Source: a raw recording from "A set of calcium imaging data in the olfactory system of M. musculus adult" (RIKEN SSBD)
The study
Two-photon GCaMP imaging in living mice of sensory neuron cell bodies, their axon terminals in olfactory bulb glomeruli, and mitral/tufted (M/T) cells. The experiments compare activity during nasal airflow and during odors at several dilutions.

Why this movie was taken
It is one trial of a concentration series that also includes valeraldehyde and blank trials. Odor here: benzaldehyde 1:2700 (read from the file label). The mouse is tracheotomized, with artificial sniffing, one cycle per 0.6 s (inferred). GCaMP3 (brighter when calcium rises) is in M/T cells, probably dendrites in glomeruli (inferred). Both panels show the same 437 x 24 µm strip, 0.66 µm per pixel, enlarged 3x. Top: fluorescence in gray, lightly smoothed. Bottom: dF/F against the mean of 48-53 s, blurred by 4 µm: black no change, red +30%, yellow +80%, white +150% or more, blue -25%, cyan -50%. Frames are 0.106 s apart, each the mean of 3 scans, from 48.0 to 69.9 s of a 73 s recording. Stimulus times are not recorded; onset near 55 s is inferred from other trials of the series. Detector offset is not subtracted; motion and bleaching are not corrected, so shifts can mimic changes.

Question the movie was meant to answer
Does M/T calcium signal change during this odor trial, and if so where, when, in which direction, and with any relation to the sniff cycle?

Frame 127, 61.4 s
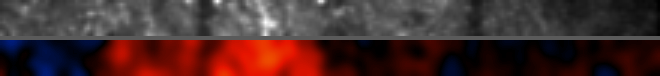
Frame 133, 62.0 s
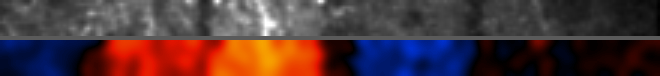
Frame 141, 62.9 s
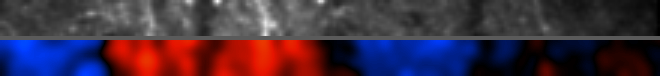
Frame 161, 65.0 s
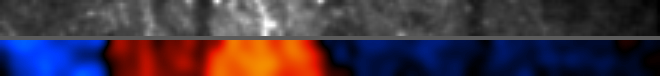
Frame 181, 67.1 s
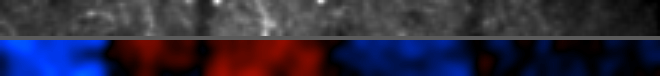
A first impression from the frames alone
The odor map inverts across at least four M/T domains within about one sniff and stays inverted for seconds. Seen: the two intermediate domains, suppressed earlier in the response, rise above rest at 61.4 s. They then peak every 0.6 s, with a plateau beneath the peaks only in the branching-process domain. The second domain goes from sniff-paced excitation to about 15% below rest, and the near-end domain sinks to about 20-25% below. Inverted M/T offset responses are known from other mice (PMC13066794). Less expected are the spatially complementary switch, the plateau confined to one of two similarly inverted domains, and its persistence beyond 8 s. Inference: prolonged disinhibition or a true offset input amplifies airflow drive. Offset time is inferred, not recorded.

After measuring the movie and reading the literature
Smell regions swap activity when the odor ends
In one trial, when a smell appears to stop, one quieted region of the mouse olfactory bulb jumps above its resting activity and one active region drops below it within about one artificial sniff, while two others had already crossed rest; none of the other three odor trials shows the same full pattern.

The boldest claim did not survive: of four domains said to invert together, two do, in one trial, and none of three other odor trials repeats the full pattern. Valve times and same-condition repeats are missing, so offset time and reliability cannot be tested.

Mitral and tufted cells often carry a trace of an odor after it has gone. Here a sharp change occurs at 61.25-61.36 s. Neighbour domain B rises by 43 points, branching domain C by 41, and second domain D falls by 48, all beyond any pre-odor step in five trials. Registration and saturation checks exclude simple artefacts, and a step at the same time is prominent in three of three other odor trials and not in the blank. Frame averaging and smoothing limit sub-sniff timing but could not create opposite steps in wide domains.

Only B and D cross rest at that moment. The near-end domain was already below rest and shows no step; it continues to about -32% and loses sniff modulation. C was above rest before offset. D recovers by about 68 s. The ON and OFF profiles correlate at -0.82 here, but -0.18 and +0.18 after the two 1:100 odors, where D stays excited, and -0.29 in the blank.

C jumps after both benzaldehyde concentrations at the same time, which argues against slow washout. B gives a sustained overshoot only after 1:2700. In valeraldehyde 1:8100 both were suppressed and neither overshot, so suppression is not sufficient. The far domain's late response after benzaldehyde 1:100 does look like washout.

Amplified airflow drive fits B roughly (mean 1.91-fold, sniff amplitude 1.51-fold) but not C (2.76 and 1.29; 3.29 and 1.05 in benzaldehyde 1:100). The difference between B and C holds for plausible floors and late in the record, but early on it vanishes if the silent floor lies much lower. Domain D gives mixed evidence on indicator compression: modulation scales with brightness in benzaldehyde 1:2700 and not in valeraldehyde 1:100. Causes such as adaptation, disinhibition or feedback are untested.

Inverted, persistent OFF maps in mouse M/T glomeruli are already published (PMC13066794), as are M/T responses to concentration decrements (PMC6397952) and juxtaglomerular rebound (PMC3578271). The first says concentration dependence is untested. Left as new are a fixed sniff period, useful because awake sniff bursts can mimic OFF responses (PMC3610170), and a hint of two forms. The source paper was not accessible. This is a new case of a known phenomenon, in one mouse and one strip.

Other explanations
1. Simple post-inhibitory rebound or release from inhibition. For: B and C were suppressed first; rebound firing seen in 4 of 7 inhibited juxtaglomerular neurons (PMC3578271). Against: in Val 1:8100 B (-30%) and C (-22%) were suppressed as much or more and neither overshot; in Bz 1:100 and 1:2700 C was above rest about 2-3 s before offset. About 25% as a sufficient cause; plausible as a component for B.

2. Residual odor at falling concentration. For: E in Bz 1:100 is suppressed in odor, then +77% at about 64-65 s, and E is excited directly by Bz 1:2700; D stays excited after both 1:100 odors. Against, for B and C: steps within about 0.2 s, C at the same time at two concentrations. About 20% for C, about 70% for E's late response.

3. Valve, flow or sniff-clock change near 61.2 s. For: blank A +24% and D step +9.3 above null. Against: blank lacks the pattern; signs differ across odors. About 5%.

4. Motion, bleaching, focus or display. Against: negligible shift in this movie, opposite signs at one moment, sharp borders. Val 1:100 did shift 0.15-0.2 of a 2-um pixel after offset, still small. About 2%.

5. Sensory-neuron or glutamate-input origin. Glutamate input and M/T calcium are closely matched, including suppression (PMC8059884). Not excluded; about 35%, overlapping the best explanation.

6. GCaMP3 compression making C look tonic. For: D in Val 1:100 loses modulation when bright. Against: D in Bz 1:2700, at comparable fold-rise, does not. About 30%.

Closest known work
PMC13066794 (opened): nearest. Same: M/T dendritic glomerular calcium, ON and OFF patterns anticorrelated (median angle 123.8 degrees), persisting for seconds, release from inhibition proposed. Differs: awake mice, Thy1-GCaMP6f, 5 s odors; the sniff-word search returned only an introductory sentence, and it says dependence on concentration remains to be tested. Left as new: the same kind of OFF pattern under a fixed artificial sniff, two concentrations compared (one trial each), and the difference in sniff modulation between two elevated domains.
PMC6397952 (opened): M/T spiking selective for concentration decrements, scaling with step size but not duration. Awake electrophysiology; no glomerular map or long after-image.
PMC3578271 (opened): OFF cells tracking stimulus duration and rebound after inhibition, in juxtaglomerular neurons rather than M/T.
PMC3610170 (opened): awake odor offset can give apparent responses through sniff bursts. Here the sniff period is fixed.
PMC8059884 (opened): glutamate onto M/T matches M/T calcium, including suppression; some slow returns after offset.
PMC11908152 (opened): non-monotonic concentration responses of M/T glomeruli, benzaldehyde included; relevant to rival 2.
PMC5719977 (not opened, abstract opening only): mitral cells adapt to continuous odor.

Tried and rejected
- Motion and saturation: negligible in the main movie. Val 1:100 shifts by 0.15-0.2 pixel.
- Display and averaging: each frame is the mean of 3 scans and the strip is 8-bit, gamma-coded, smoothed. At 0.106 s there are about 5.6 frames per sniff, so sub-sniff timing and exact peaks are limited, but blur of 4 um and averaging cannot make opposite steps in domains 60-80 um wide. The excerpt ends at 69.9 s, so persistence beyond it is unseen. It is a single optical plane, not a projection; out-of-focus light may leak (the dark B/C gap rose 26% at 61.4-63 s). Detector offset scales percentages.
- Blank as an explanation: no such pattern.
- A general rule of inversion: ON-OFF r at 62-65 s is -0.82 here but -0.18 (Bz 1:100), +0.18 (Val 1:100), -0.56 (Val 1:8100), -0.29 (blank); the blank shows that modest negative values mean little. At 66-69.9 s: -0.84, -0.63, -0.72, +0.06, -0.32.
- Suppression alone predicting rebound: fails in Val 1:8100.
- Plateau only in C: fails, B's troughs rise too.
- B as pure gain: not exact at a -30% floor; floor-dependent.

